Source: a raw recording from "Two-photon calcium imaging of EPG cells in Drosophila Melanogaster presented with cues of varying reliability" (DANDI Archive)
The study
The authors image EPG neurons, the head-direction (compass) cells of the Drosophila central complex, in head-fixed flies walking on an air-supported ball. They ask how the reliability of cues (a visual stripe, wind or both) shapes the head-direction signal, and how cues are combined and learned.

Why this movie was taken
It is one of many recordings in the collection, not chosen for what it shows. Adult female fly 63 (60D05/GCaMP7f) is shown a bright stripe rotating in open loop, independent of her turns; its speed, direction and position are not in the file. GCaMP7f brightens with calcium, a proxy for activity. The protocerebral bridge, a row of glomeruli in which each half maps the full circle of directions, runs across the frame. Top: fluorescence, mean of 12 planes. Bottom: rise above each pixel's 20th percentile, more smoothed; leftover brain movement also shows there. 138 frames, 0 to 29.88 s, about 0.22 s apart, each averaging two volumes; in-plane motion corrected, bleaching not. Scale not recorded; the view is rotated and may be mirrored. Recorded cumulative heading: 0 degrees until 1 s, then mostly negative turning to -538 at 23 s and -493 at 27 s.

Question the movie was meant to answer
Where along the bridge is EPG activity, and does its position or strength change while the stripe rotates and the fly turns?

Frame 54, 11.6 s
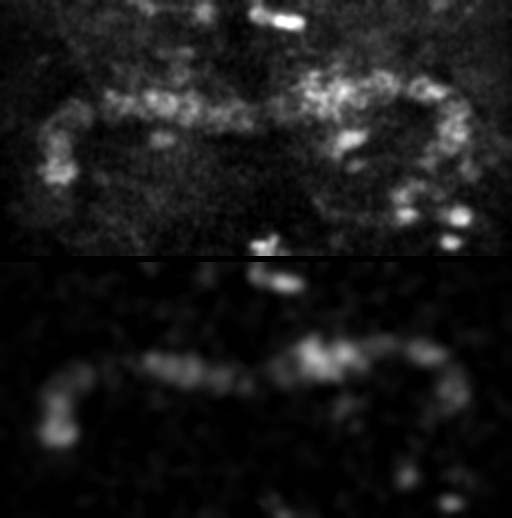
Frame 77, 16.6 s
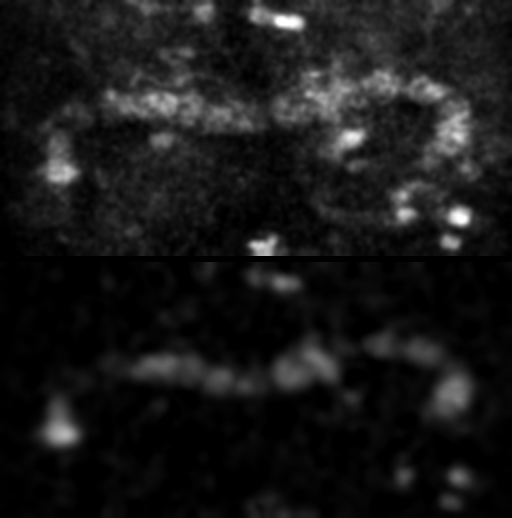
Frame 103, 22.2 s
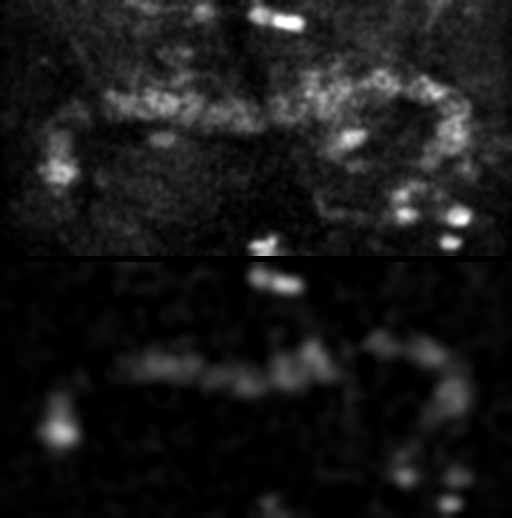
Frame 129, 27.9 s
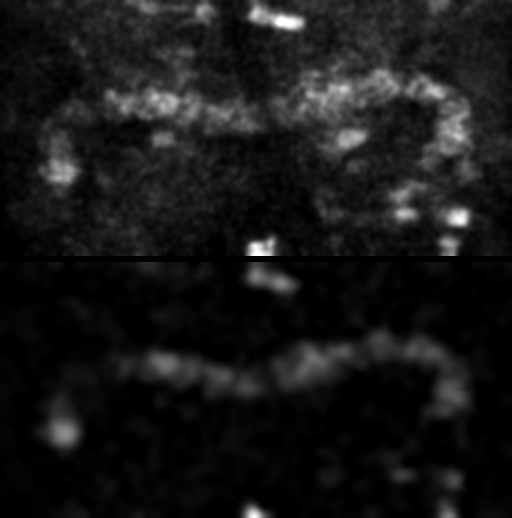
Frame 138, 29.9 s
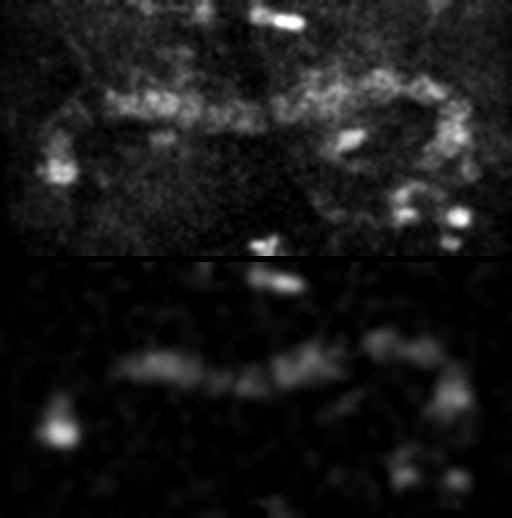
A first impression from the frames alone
Off-bridge spots brighten in step with one phase of the compass cycle. Seen: from about 7.6 s these spots rise and fall with the bump. They are stronger when the first half's outer tip and the second half's midline end are active (9.4, 15.3, 17.0, 18.8, 22.9, 24.6, 26.4 s) or at a handover (10.9, 13.5, 21.2 s). They are weaker during the mid-half hold (8.5, 10.0, 14.4, 16.1, 19.6, 23.8, 25.5, 27.3 s). A slow rise and later partial fall lie under this rhythm. My notes said off-bridge spots do not follow the bump, but that described another pair early on. Inference: these could be EPG cell bodies or neurites tuned to that phase, labelled non-EPG cells driven by the stripe, or an artefact. Artefacts could be cyclic brain movement, or motion correction being pulled by the changing bridge pattern. The contact sheet samples only about two frames per cycle, so the lock needs the full trace.

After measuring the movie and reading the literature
Off-bridge spots follow the fly's compass signal
Two bright spots beside the fly's compass structure, possibly bodies of compass neurons, brightened once in every one of 11 compass cycles, about a quarter of a second after the compass region they match.

What these spots are could not be tested: no single planes, no traced process. What they do could be.

EPG neurons form the fly's compass. Their arbors fill the protocerebral bridge, and an active patch moves along it as heading, or here a rotating stripe, changes. Cell bodies lie outside the bridge. The first reader saw a compact off-bridge pair brighten with one phase of the cycle.

The rhythm is real. Over every frame the pair oscillates at 1.9 s with the bridge. Both spots are brighter after the outer-tip/midline phase in 11 of 11 cycles; seven other blobs score 3-9. In an unbiased scan of 32 off-bridge maxima they rank first and second. The swing is modest, about 4-6% of brightness against 40-50% in active glomeruli. Displacement of the pair lacks the rhythm and fitted brightness has it. Against this, other blobs and shifts explain 45% of the bright spot's variance, and the dim spot's surround shares much of its signal (R2 0.43 against 0.54, 0.23 left after subtraction). Averaging 12 planes could mix in light from other depths; that explains neither the isolation of the spots nor their lag. Two-volume averaging limits timing to 0.22 s frames.

The pair peaks 0.22 s after the outer tip, so it also looks bright at handovers. In the same fly's second stripe recording each spot repeats in 12 of 14 cycles, and the bump travels the other way. The bright spot still lags the tip, by 0.21 and 0.29 s; the dim spot by 0.24 and 0.41 s. Tuning offsets should reverse sign, so averaging suggests a delay of 0.23-0.28 s (bright) and 0.31-0.36 s (dim). This assumes equal delays, and against one candidate glomerulus (x=340) the lag in the main movie alone is zero.

Elsewhere the evidence is mixed. One fly 62 spot is firm in 2 of 2 movies; its neighbour vanishes after surround subtraction, and flies 44 and 65 have coupled background. Of 12 coupled spots in these flies, 9 follow the bridge by 1-3 frames, one by 5, and two precede it. I therefore claim the delay only for this pair.

The likeliest explanation is ordinary: labelled EPG bodies or neurites with slower calcium than their arbors. Identity and mechanism are inferred. A different labelled cell remains possible.

The source analyses only masked bridge regions. The nearest paper opened, PMC5440168, reports somatic recordings matching calcium imaging in related P-EN cells. What is left as new is calcium from one off-bridge pair, locked to and lagging the bridge.

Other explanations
1. Non-EPG labelled cell with the same rhythm: about 15%. For: identity untested; stripe-driven and compass-driven activity cannot be separated here. Against: off-bridge coupling also occurs with wind as the only cue (fly 44, 3 of 6 spots), but one fly, different cells, and background couples too.
2. Bridge light or neuropil from other depths in the 12-plane mean: about 7%. For: ring R2 0.25 (bright) and 0.43 (dim), though rings may hold the pair's own halo. Against: R2 0.33 and 0.23 remain after ring subtraction; spots are isolated in the phase map; 30 of 32 other off-bridge maxima are weaker (a check scan, the pair being the two others).
3. Brain movement or registration pulled by the bridge: about 2%. Against: displacement lacks the rhythm. In-plane only; axial movement was not measurable, though other bright blobs do not follow.
4. Stripe light leak: about 1%. Against: background amplitude 1.5 raw units against 23.

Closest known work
Nearest opened: PMC5440168 (passages). E-PG bump in bridge and ellipsoid body; somatic patch recordings of P-EN cells broadly agree with their calcium imaging. Same: a body reports a compass-circuit signal. Differs: P-EN not E-PG, patch not somatic calcium. Left as new: off-bridge calcium lock and delay in one pair of spots.
PMC12321575 (passages opened): source; bridge ROIs only.
PMC10881393 (passages opened): jGCaMP7f EPG imaging in the bridge; patch recordings of PFL3 cells tuned to heading.
PMC6283239 (passages opened): E-PG anatomy and cell numbers, no physiology of bodies.
PMC4407839: could not be opened; cited by the source for the driver.
Searches in checks found no report of EPG soma calcium lagging the bridge. Papers I recall with EPG whole-cell recordings did not come up, so this absence is weak.

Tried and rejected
Phase correlation failed in this library version; replaced by a gradient least-squares fit. 'All off-bridge spots follow the bump': rejected, scan median SNR is 1.4. The reader's early pair (x~400-405) is weak (SNR 2.2-4.1, lock 0.51-0.76). Slow brightening as a tuned signal: rejected, shared. Best-lag fits to bridge components in this fly's two movies: not informative, R2 repeats with the cycle. A delay common to every fly's spots: not claimed, 3 of 12 fall outside 1-3 frames.

